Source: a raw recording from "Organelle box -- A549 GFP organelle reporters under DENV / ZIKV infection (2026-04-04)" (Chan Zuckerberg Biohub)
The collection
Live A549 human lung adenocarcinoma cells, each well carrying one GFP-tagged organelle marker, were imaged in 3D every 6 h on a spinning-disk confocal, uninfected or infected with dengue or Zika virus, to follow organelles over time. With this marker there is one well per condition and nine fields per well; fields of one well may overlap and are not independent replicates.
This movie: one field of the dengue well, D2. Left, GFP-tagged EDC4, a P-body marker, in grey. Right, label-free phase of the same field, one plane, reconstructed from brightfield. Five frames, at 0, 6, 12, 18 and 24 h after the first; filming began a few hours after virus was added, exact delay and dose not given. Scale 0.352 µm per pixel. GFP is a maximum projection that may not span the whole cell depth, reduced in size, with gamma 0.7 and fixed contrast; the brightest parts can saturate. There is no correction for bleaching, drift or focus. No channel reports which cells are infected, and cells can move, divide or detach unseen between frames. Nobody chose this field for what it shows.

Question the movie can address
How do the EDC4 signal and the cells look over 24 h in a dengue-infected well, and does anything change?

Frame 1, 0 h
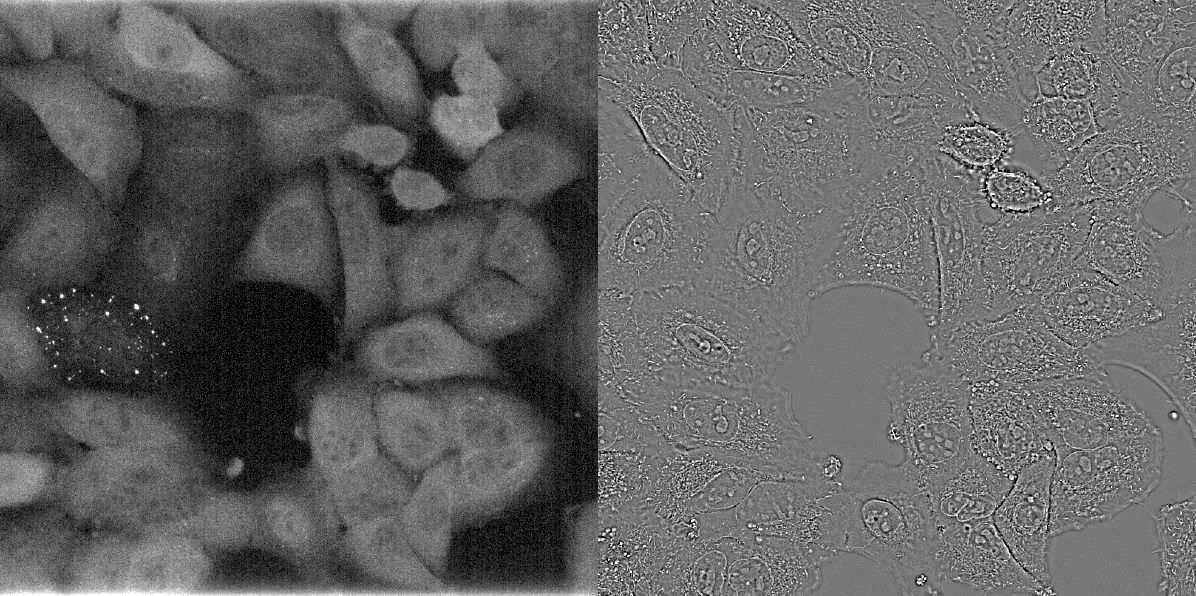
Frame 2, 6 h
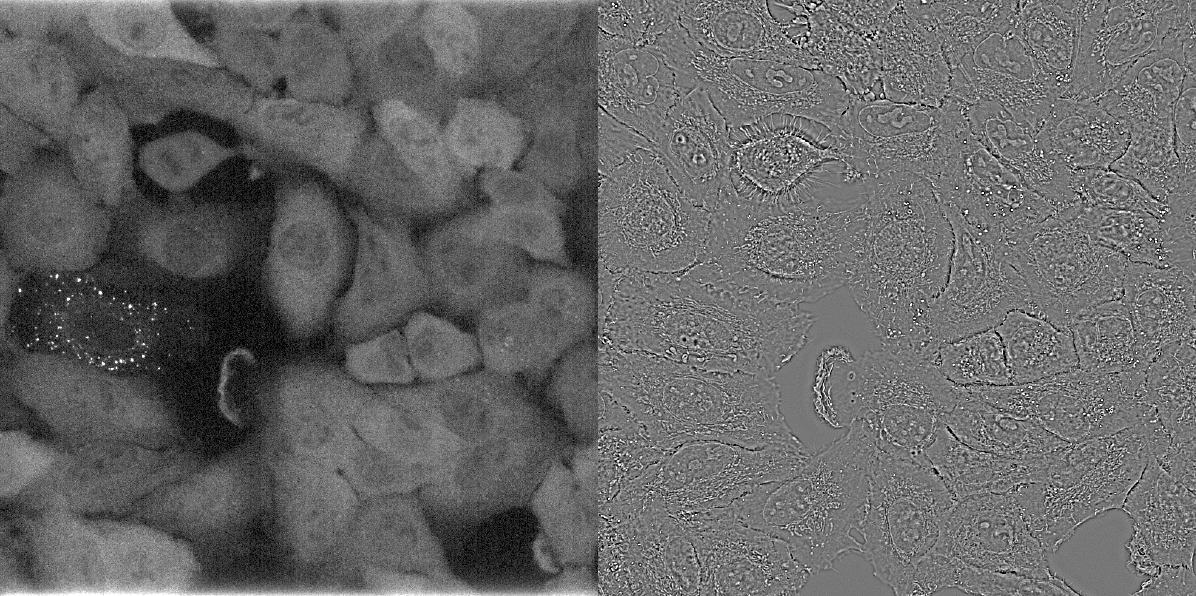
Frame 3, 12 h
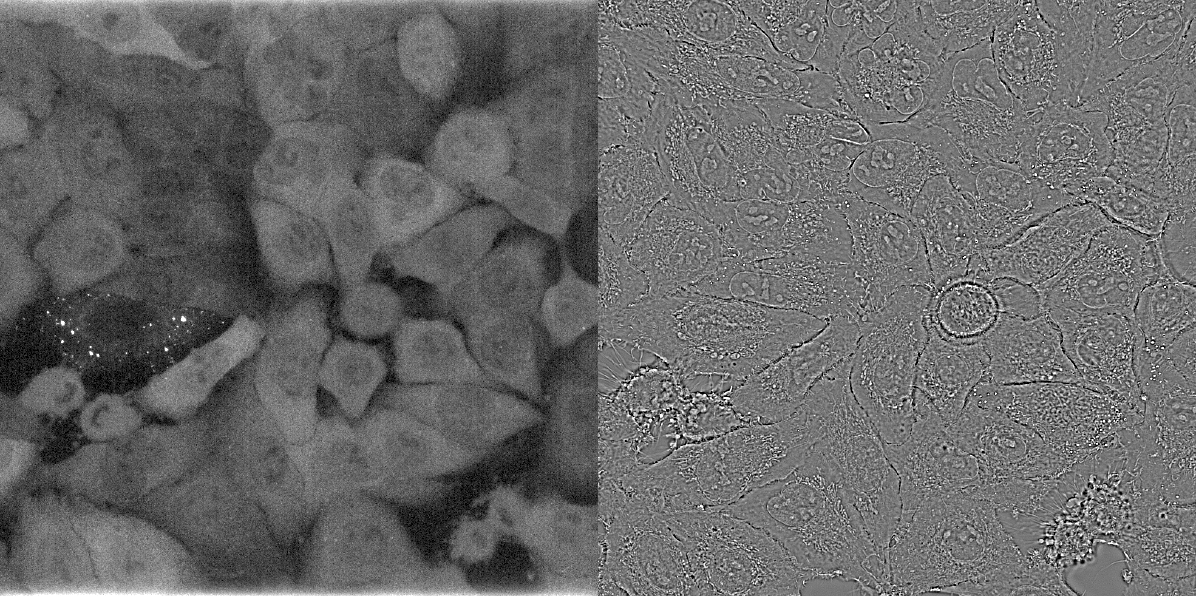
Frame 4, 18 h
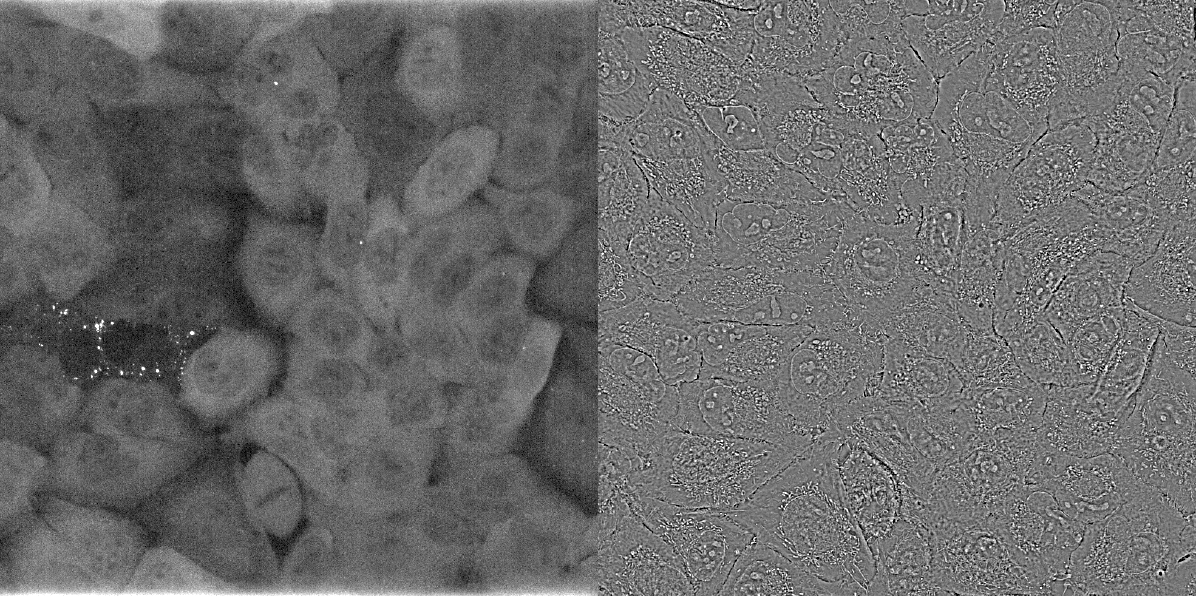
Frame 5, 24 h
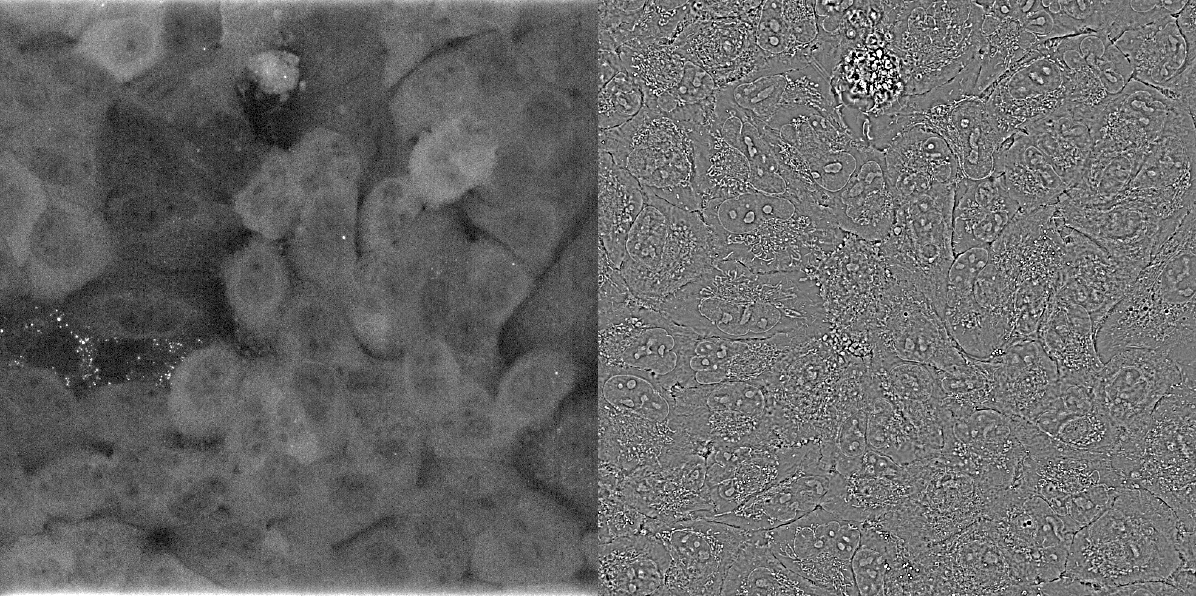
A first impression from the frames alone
Two distinct GFP states: many puncta with a dark nucleus, or no puncta with a GFP-filled nucleus. Seen: one cell carries dozens of bright EDC4 puncta over dim diffuse signal, while almost all neighbours show brighter, even GFP in cytoplasm and nucleus. At 18-24 h the punctate position has two dark, GFP-poor nuclear areas. Few cells look intermediate. Established: EDC4 is mainly a cytoplasmic scaffold that concentrates in P-bodies. Inference: the punctate cell may be one of few with intact tagged EDC4, while the neighbours' glow may be cleaved tag, mis-tagging or autofluorescence. If so, most cells here cannot report P-bodies, and a lack of change in them says little about dengue. A true difference in condensation state is the alternative. A similar punctate cell in an uninfected field argues against a virus-specific cause.

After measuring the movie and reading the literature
Bright P-body dots show in few cells
In this lung-cell line with a glowing P-body marker, only about one cell in twenty or fewer shows many bright spots, with or without dengue, which suggests an uneven reporter, although spots and background glow vary separately rather than forming two clean cell types.

What decides the cause cannot be tested here: no untagged cells, blot, genotype, co-stain or infection marker. The following is what the pixels show.

EDC4 is a P-body scaffold, so a faithful EDC4-GFP reporter should give cytoplasmic dots in most cells. In the main movie one cell does, and its neighbours glow evenly. That contrast is real: 28-58 strong puncta in every frame against 0-2 in the inverted control, in 1 of 20 cell positions at 0 h, the rest having at most one. Its diffuse signal is about half its neighbours' or less.

Is this rare without virus too? In three uninfected fields, 1 of 63 positions has ten or more strong puncta, 2 have 4-7 and 60 have two or fewer. Puncta stamped from the main cell into the others are found 93-100% of the time, so comparable bodies would have been seen; weaker ones might not. Dengue is thus an unlikely cause of the main cell, which is punctate at the first frame. Frequencies cannot be compared between conditions, with one well each.

The two-state description is too simple. The nucleus is not dark at 0 h. DENV_7 has puncta with bright diffuse GFP, and uninfected_1 a dim cell without puncta. One ZIKV_1 cell goes 1, 0, 0, 3, 29 with steady diffuse signal, and another DENV_7 cell shows dots only at 12 h. So puncta and glow vary separately, and at least one diffuse cell gained puncta.

That counter-example is itself uncertain: its puncta, like those of DENV_7 at 24 h, sit in granular phase texture, unlike the main and uninfected_6 cells and DENV_7 at 0 h. They may be vesicles or a failing cell.

My inference, about 50%, is an uneven reporter such as a mixed tagged pool. Support is the rarity, persistence and probable inheritance of puncta, and that puncta hold only about 11% of the missing light, a lower bound. Mixed alleles in tagged cells are known (PMC11037917), and the record is silent on clonality. What is left as new is this line's behaviour, a caution more than a discovery.

Could processing have produced it? A maximum projection that misses depth can hide bodies, overlay neighbours and make flat cells dim; gamma and clipping distort brightness and puncta light; 6-h gaps leave identity and division inferred. These could change counts and the dimness, but not easily make one cell punctate among neighbours for five frames.

For the fields counted, most cells show no strong EDC4 puncta even uninfected, so no change in them says little about dengue.

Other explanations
1. Real difference in P-body assembly with an intact, uniform reporter (about 20%). For: ZIKV_1 cell gaining puncta, intermediates, second DENV_7 cell with transient dots. Against: rarity of puncta in uninfected cells, nuclear filling, limited light in puncta, apparent persistence past a probable division whereas PMC3534667 found no memory of P-body number.
2. Expression heterogeneity or silencing of one construct (about 15%). For: diffuse levels vary several-fold. Against: masking by bright glow, tested by stamping, recovers 93-100%; a dim cell lacks puncta.
3. Puncta are not P-bodies but vesicles, autofluorescent or degenerative granules (about 15% for the main cell, about 50% for DENV_7 and the ZIKV_1 switching cell). Phase texture at puncta vs shifted null: DENV_7 24 h 50.4 vs 43.7±1.0 and ZIKV_1 51.2 vs 44.6±2.4 are raised; DENV_7 0 h 42.0 vs 40.2±2.3, main 0 h 20.4 vs 19.4±1.3, main 6 h 27.7 vs 27.7±1.2 and uninfected_6 33.6 vs 32.5±1.3 are not. Signed phase contrast exceeded null only in DENV_7 24 h (3.71 vs -0.31±1.84). One phase plane against a projection, so absence is weak evidence.
4. Virus-caused: disfavoured for the main cell (present at first frame, uninfected counterpart); open for late ZIKV_1 cell. No infection marker.
5. Projection, focus or display artefact: see report; cannot create one punctate cell among in-focus neighbours in five frames, but can alter counts and dimness.

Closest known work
Nearest: PMC11037917 (opened by passages): split-mNeonGreen tagging in iPSCs; isolated clones had tagged, mutated-tag, indel and wild-type alleles, so clonal isolation is advised. Same: tagged pools are genetically mixed. Differs: iPSCs, not EDC4, and no diffuse-versus-punctate result. Left as new: only this line's low fraction of punctate cells and its separately varying glow.
PMC12346671 (opened by passages): random integration gives false-positive cells in knock-in pools. Differs: T2A-GFP at TSPAN8.
PMC3534667 (opened by passages): P-bodies disassemble in mitosis, number rises to 7±3 in S/G2, no memory in daughters. Differs: U2OS, GFP-Dcp1a and Hedls staining.
PMC9987799 (opened by passages): EDC4 domains in P-body assembly; NBDY co-expression leaves NLS-EDC4 diffuse in many cells. Differs: transfected HEp-2.
PMC5309953 (opened by passages): P-body markers in A549; IRAV moves to dengue replication complexes. Differs: EDC4-GFP not studied in passages read.
PMC12475165 and PMC10862950 (not opened): Ebola VP35 binds EDC4.

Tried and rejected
Looser threshold 0.08: up to 17 false spots in the inverted control, so 0.12 was used.
Masking of puncta by bright glow: rejected for puncta as strong as the main cell's (93-100% recovery).
Sequestration of diffuse pool into puncta as the cause of dimness: about 11%, not excluded outright because of clipping and the assumed reference level.
Whole-field counts mix noise with one or two cells, so not used to compare conditions.
uninfected_6 values in a check include the saturated lower border, so only the 24 h cell away from it is used.
A folder other3 appeared in /data and entered a check automatically; it could not be viewed and is not used.
A last literature search was refused, so absence from print is weakly tested.

